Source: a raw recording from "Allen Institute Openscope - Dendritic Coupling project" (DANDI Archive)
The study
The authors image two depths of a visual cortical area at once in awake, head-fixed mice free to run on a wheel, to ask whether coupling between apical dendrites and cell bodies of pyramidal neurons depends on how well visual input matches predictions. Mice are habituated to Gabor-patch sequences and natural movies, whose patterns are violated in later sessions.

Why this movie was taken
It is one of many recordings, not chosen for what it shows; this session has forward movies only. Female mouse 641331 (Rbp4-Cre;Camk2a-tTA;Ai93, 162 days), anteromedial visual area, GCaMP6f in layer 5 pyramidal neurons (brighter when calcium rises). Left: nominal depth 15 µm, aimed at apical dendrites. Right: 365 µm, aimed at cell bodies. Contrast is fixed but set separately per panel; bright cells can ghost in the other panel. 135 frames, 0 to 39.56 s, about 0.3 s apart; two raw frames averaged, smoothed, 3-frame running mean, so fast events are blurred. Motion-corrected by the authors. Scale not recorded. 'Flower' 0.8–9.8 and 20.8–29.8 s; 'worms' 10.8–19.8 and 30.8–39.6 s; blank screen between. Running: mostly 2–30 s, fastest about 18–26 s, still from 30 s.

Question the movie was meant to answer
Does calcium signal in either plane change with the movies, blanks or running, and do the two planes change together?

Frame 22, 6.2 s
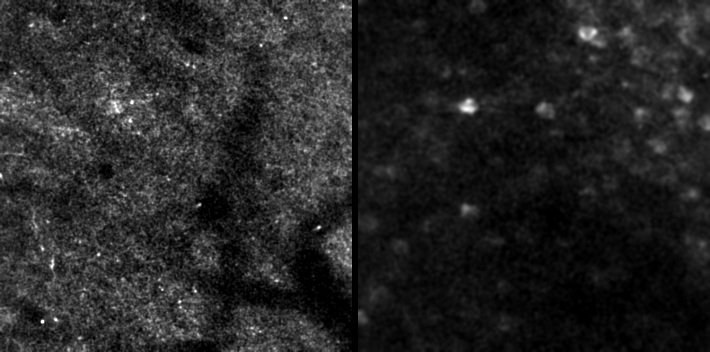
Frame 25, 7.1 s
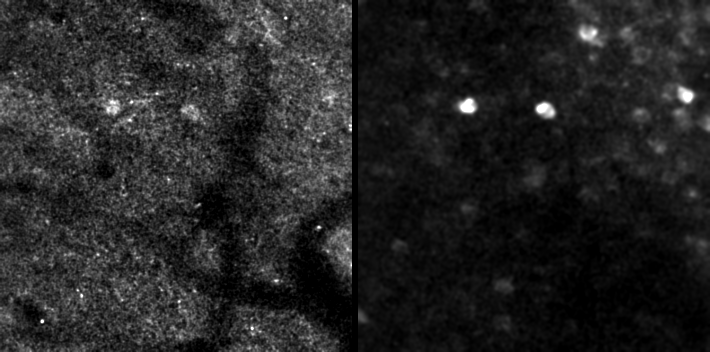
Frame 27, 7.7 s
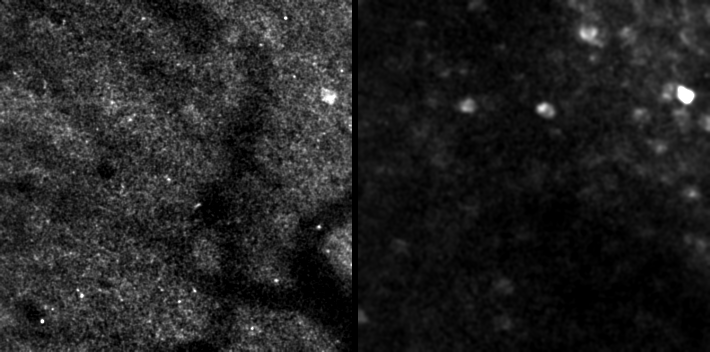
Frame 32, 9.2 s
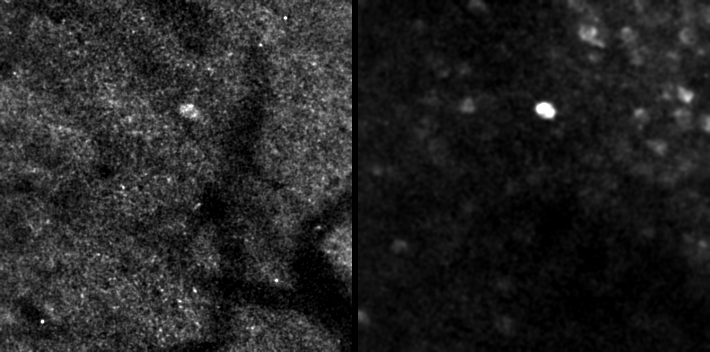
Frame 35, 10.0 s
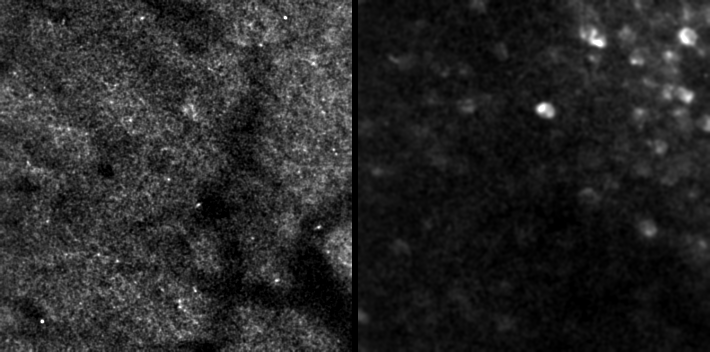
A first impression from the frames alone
A double-peaked layer 5 calcium time course repeats almost exactly 20 s apart, in the same phase of flower. Seen in frames: in both flower showings the nearer soma holds a plateau (about 5.0-6.2 s and 25.4-26.3 s), surges just after the outer soma fires (about 6.5-7.1 s and 26.9-27.2 s), dips (8.0-8.3 s and 28.0 s), rebounds (9.2 s and 29.2-29.8 s) and decays around movie end. The outer soma jumps at 5.9-6.3 s and again at 26.0-26.3 s. Known: natural movies can evoke sparse, reliable responses in visual cortex. Inference: matching several inflections in order is much harder to get by chance than one coincident burst, so these cells probably follow the scene sequence. A soma at the outer cell's matching position behaved similarly in a recording four days later. Elapsed time since movie onset, or an internally generated sequence started by the movie, could also contribute.

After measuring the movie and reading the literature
A deep neuron marks one moment of a film
A neuron in a mouse's higher visual cortex lit up about 5.4 seconds into the same short film on all four showings examined, two on one day and two four days later (same cell by image alignment), while a second neuron repeated its double peak only approximately, in two showings, and could not be found again.

What is not settled comes first: whether the picture on screen or time within the flower film sets these events. The stimulus frames and reversal moment are not available, and a mirror-replay test was inconclusive. The claim kept is narrow: one cell, four flower showings.

The outer cell gives one brief calcium event per flower film, rising 5.32 and 5.37 s after onset. Four days later, the cell at its aligned position rises 5.38 s into flower and 5.40 s into flower played forward then reversed. That is 4 of 4 flower showings, against 1 of 2 worms and no comparable event in 2 Touch of Evil showings. Identity is inferred: the fields register (r 0.66), the match is 4.5 px off, and only 3 of 60 cells that day fit the same time course as well.

The nearer cell repeats the order plateau, surge, dip and second peak in 2 of 2 showings (r 0.89), with surges within about 0.1 s. But the plateau starts 0.9 s later the second time, the decay is longer, and an onset event appears once. 'Almost exactly' overstates it. It could not be found four days later. The outer-then-nearer pairing, offered as flower-specific, also occurs in worms 1, so it is no signature of flower.

Other cells share the moment: 5 of 49 here and 9 of 58 on day +4 peak near 6 s in both flower showings. Across 17 matched cells, the flower pattern carries over days (r 0.51; 0 of 2000 identity shuffles as high; 0.43 without the outer cell), though only 4 exceed 0.7 and 6 are negative. Against the population reading, raw flower correlation in this clip vanishes without the two cells (-0.06); only the z-scored one stays above its null. Another mouse shows no repeat.

Elapsed time or running alone fails on Touch of Evil, but running may set gain: the event is missing in worms 2, when the mouse was still. Averaging widens events and clipping flattens peaks; neither creates a fixed phase on two days, and motion is negligible.

The best reading is an ordinary film-locked response (inference). Time-fixed, gain-variable movie episodes are known in V1 layer 2/3, and nearly all AM-PM units are movie-tuned. What remains new is one AM layer 5 cell followed over four days. No paper on this dataset was found. The raw sessions, with stimulus frames and reversal times, would decide.

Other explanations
1. Elapsed time since any film onset (about 0.04 as sole cause). For: outer fires at 5.3-6.2 s in three consecutive films here. Against: absent at that phase in worms 2 and 2 of 2 Touch of Evil.

2. Film-specific internal sequence started by the flower opening (about 0.1). For: the outer event persists in forward-then-reversed flower. Not separable here: population similarity stays forward to about 6 s, and after a 6.1 s pivot mirror r is 0.57 vs forward 0.54, so reversal may have come at or after the event.

3. Running or arousal (about 0.05 as sole cause; plausible as gain). For: all outer events occur while running, and worms 2, when still, has none. Against: running continued through Touch of Evil without a large event; LM cells repeat across a mostly still and a running flower showing (pooled r 0.50, 1% of shifts as high). No running-matched test of the outer cell could be run, since speed is given only in 2 s bins.

4. Outer-to-nearer coupled sequence (about 0.1, pairing only). For: same order and similar lag in worms 1. Against: does not explain the fixed outer phase on two days.

5. Chance (nearer about 0.1; outer very low). A shared busy moment near 6 s of flower, in 5 of 49 and 9 of 58 ROIs, makes single-cell agreement less remarkable, but is itself film-locked.

6. Processing. The 2-frame average and 3-frame running mean widen events and raise r, and the 39.6 s excerpt was chosen without regard to them, but neither can place events at one film phase on two days. Clipping flattens peaks, not onsets. Motion, duplicated frames and crosstalk are excluded as cause.

7. Wrong cell on day +4 (about 0.05-0.1).

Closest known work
Nearest: PMC8397750 (opened, targeted passages): V1 layer 2/3 cells give sparse episodes fixed in time in a repeated natural movie but variable in gain over weeks. Same: fixed episode times, changing gain, across-day persistence. Differs: V1, L2/3, trial averages over weeks. Left as new: one AM layer 5 soma in single showings over 4 days, including a partly reversed film.

PMC10619982 (opened, targeted passages): 97% of AM-PM units movie-tuned, more than 5 movie-fields per visual neuron, tuning intact in immobile or running mice. Differs: spikes, not L5-labelled, not followed over days in the passages read.

PMC8397766 (opened, targeted passages): natural-movie responses in V1 drift over weeks, including 121 L5 neurons. Differs: V1, trial-averaged.

PMC6974354 (abstract in search only): L5 soma-tuft coupling in V1; different question.

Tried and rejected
Clipping or crosstalk as source of the double peak: ghosts show the same shape. Motion and repeated frames: none. Nearer-cell counterpart on day +4: mapped position (116,170) is dark, and a local search gave no bright soma with its flower time course. Mirror-replay test: inconclusive. Another mouse (rec_15985815): population r -0.11, but different cells, denoised data and partly reversed playback. Per-cell significance does not discriminate: 8 of 40 ROIs p<0.05 for flower, 7 of 40 for worms/worms, 6 of 40 for flower2/worms2. Raw population r in this clip as evidence beyond the two cells: rejected, -0.06 without them; only the z-scored version (0.13) survives.

